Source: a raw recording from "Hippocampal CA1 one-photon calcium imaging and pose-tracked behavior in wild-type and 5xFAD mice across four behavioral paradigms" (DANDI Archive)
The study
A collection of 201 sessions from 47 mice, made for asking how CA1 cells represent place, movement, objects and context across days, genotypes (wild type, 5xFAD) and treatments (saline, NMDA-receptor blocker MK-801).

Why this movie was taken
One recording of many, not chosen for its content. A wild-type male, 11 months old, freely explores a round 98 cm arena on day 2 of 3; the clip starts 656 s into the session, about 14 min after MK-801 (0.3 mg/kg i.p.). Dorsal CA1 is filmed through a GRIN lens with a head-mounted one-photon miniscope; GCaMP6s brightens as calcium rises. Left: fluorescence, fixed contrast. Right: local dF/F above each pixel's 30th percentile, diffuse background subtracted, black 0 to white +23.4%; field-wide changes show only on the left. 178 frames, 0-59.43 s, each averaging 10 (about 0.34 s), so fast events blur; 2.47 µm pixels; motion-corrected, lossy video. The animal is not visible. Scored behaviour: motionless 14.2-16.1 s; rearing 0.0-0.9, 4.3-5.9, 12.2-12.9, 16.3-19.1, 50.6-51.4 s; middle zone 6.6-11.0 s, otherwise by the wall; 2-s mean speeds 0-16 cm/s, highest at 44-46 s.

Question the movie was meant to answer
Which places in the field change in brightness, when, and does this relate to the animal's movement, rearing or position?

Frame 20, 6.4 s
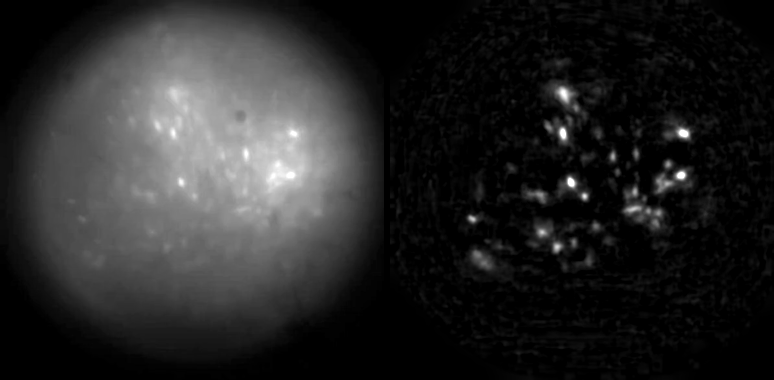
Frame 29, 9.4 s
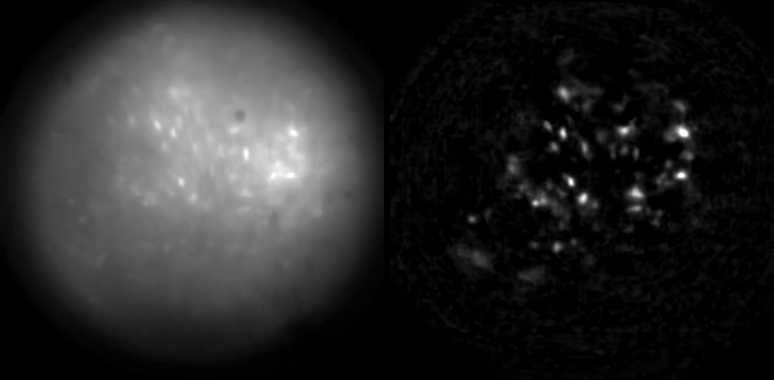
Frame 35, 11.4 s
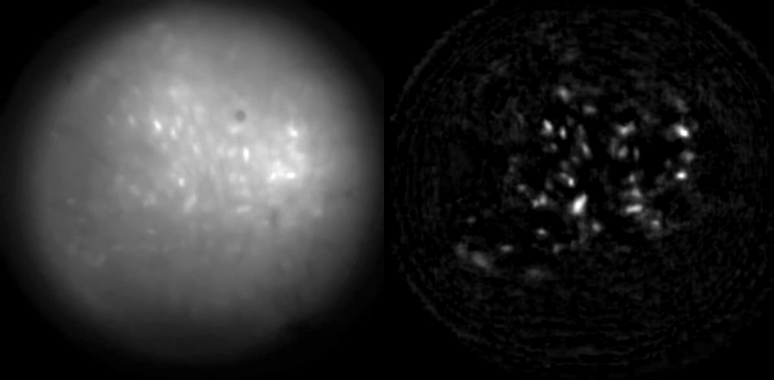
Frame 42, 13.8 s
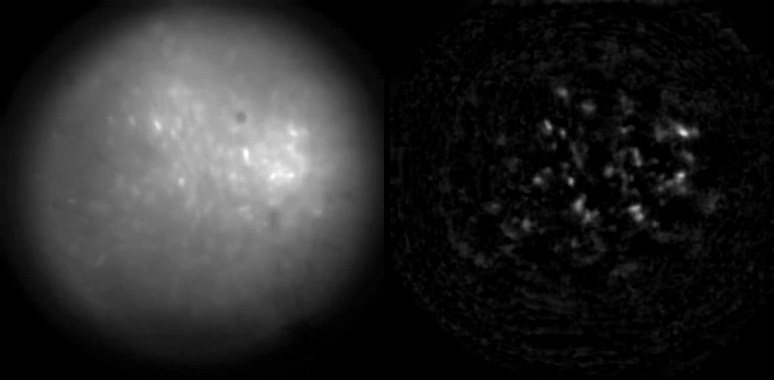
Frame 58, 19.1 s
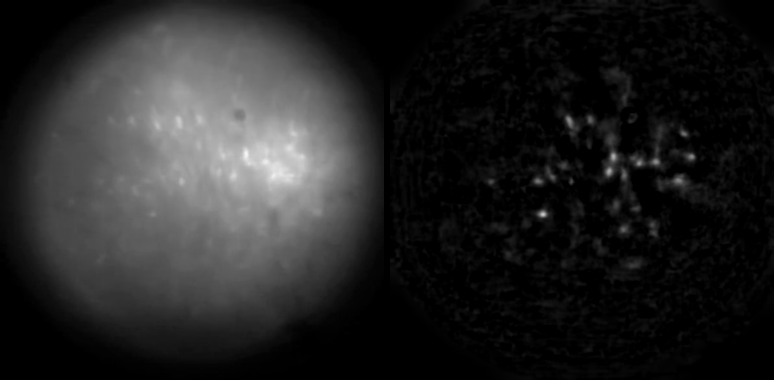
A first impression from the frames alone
Part of the middle-zone ensemble seems to reassemble about 28 s later by the wall. Seen: sites at the same three positions are raised together at 8-11 s (middle-zone crossing) and again at 36-40 s (wall zone, no rear). The initially brightest cell fades by about 14 s and is inconspicuous through most of 19-34 s, then saturates again. The notes treat the 35-39 s group as new and do not report this return. Inference: CA1 may be re-entering part of an earlier population state, set by a variable shared by both epochs (heading, speed, distance travelled) rather than by zone. Alternatives are chance overlap among a few very active cells, or neighbours a few micrometres apart mistaken for the same cell; the mid-field match is only approximate.

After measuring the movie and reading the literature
Two cells fire again, not an ensemble
Of three bright spots thought to switch back on together in a mouse's hippocampus, two are the same cells firing again at different times, the third is mostly a neighbouring cell, and no return of a larger group could be shown beyond chance.

First, what could not be tested: the mouse's heading and exact position, and the authors' own cell outlines. Demixing here is a local factorisation of display data.

CA1 cells commonly fire more than once in a minute of exploration. Did three bright sites seen during the middle-zone crossing (8-11 s) return as a group by the wall (36-40 s)?

The image is steady (residual shift at most 0.25 px). Two of three sites are the same cells: the left pair cell (patch correlation 0.87) and the bright cell (0.91), both after falling to baseline. The pair's other cell does not return. The mid-field site is mostly a wrong match: early and late sources lie about 14 µm apart with different shapes. Whether the early mid-field cell returns weakly depends on the template used to remove its neighbour (7 units or under 1).

The timing speaks against a reassembled group. Late rises come at 31.6, 34.9 and 35.6 s, and the bright cell was high before zone entry. Of 26 sources rising in the first epoch and 16 in the second, 2 are shared, as chance predicts (2.0, p 0.60). With decay near 6.6 s, separate events overlap in one window.

Brightness is less clear-cut. Four of about 20 active sources are shared, against 2.2 to 3.5 expected. Uncorrected, the two windows do resemble each other (p 0.007 to 0.03 by correlation), even without the bright cell (p 0.041) or without it and the pair cell (p 0.035), and in two other extractions (p 0.015, 0.052). But the windows were chosen after viewing. Corrected for that choice, p is 0.16, and 0 of 12 variants fall below 0.05. That corrected test detects six planted cells but misses three, so a return of a few cells is unproven rather than excluded.

No shared cause is shown. Only the pair cell follows speed (uncorrected p 0.03), and its rises do not. Zone fits poorly. Single-cell place fields revisited are plausible but untested.

Averaging ten frames cannot make these gaps; one-photon blur can merge neighbours, as at the mid-field site.

In 6 of 6 movies some strong sources fire twice at least ten seconds apart; brightness-based ensemble recurrence passes in 0 of 6, and the events version in 1 of 6, uncorrected. The record reports no recurrence. The nearest opened paper, PMC6971911, already measures repetitive CA1 population activity. The finding is right about two cells, unproven as a group, and ordinary.

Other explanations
1. A true small co-active group (bright cell, (293,133), perhaps the early mid-field cell) returns near 35 s: about 12%. For: rises at 34.9, 35.2 and 35.6 s; the nominal tests above. Against: they rose at different times in the first epoch; (293,133) returns at a third; the mid-field share depends on the template; only 7 onsets fall in the 1.7 s around 35 s, against 12-14 at the movie's busiest moments and a shuffle limit of 14.

2. A shared variable such as speed drives the set: about 5%. The pair cell follows speed (r 0.70, shift p 0.03, not corrected for 8 cells) but its rises do not (0.02); the others give r 0.22, 0.00 and 0.18. Heading and place are untested, so single-cell place fields revisited remain possible.

3. Zone code: not supported. Bright, (293,133) and (181,182) are already high before entry, and the second epoch is by the wall.

4. Processing artefact: 10-frame averaging (0.34 s) and 30th-percentile baselining cannot create the 20-s gap or move a spot 14 µm, and the left panel gives the same traces. One-photon projection and blur can merge neighbours and did at site 2. The 60-s excerpt limits power and allows chance pairs. Right-panel clipping hides amplitude, so the left panel was used for demixing.

5. Persistence of the first event: excluded for sites 1 and 3, which return to baseline.

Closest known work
Nearest: PMC6971911 (passages opened): repetitive CA1 population activity by sliding-window correlation matrix and NMF ensembles in exploring mice. Same: kind of test, CA1 miniscope. Differs: genotype comparison, no drug. Left as new here: nothing established.

PMC11592077 (passages opened): MK-801 0.2 mg/kg, CA1 imaging in open field; lower fluorescence, raised pairwise correlations, lower spatial correlation. Differs: no recurrence of one ensemble within a minute in the passages read.

PMC8775446 (passages opened): CA1 place cells scored at each field visit on a circular track. Same: single cells firing repeatedly. Differs: no MK-801, position known.

PMC3137630 (passages opened): single CA1 cells have several irregular fields in a large box, while the across-cell pattern stays location specific. Same: one ordinary way for a cell to fire again with other partners. Differs: rats, electrophysiology.

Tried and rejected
- First maximum-over-pairs shuffle: allowed lags to 55 s, where wrap-around inflated the null and even 15 planted cells were missed. Replaced by lags 20-36 s.
- Fixed-window p of 0.007-0.03: reported, but not taken as proof, because the windows were chosen after viewing.
- Bleed test at the mid-field site: result depends on the template; left undecided.
- Synchrony at 35 s as unusual: no, 7 onsets against a shuffle limit of 14.
- Events test in 62-source F48, p 0.013: one of six, uncorrected, not pursued.
- Not possible here: CNMF-E on raw video, the authors' footprints, heading and position.

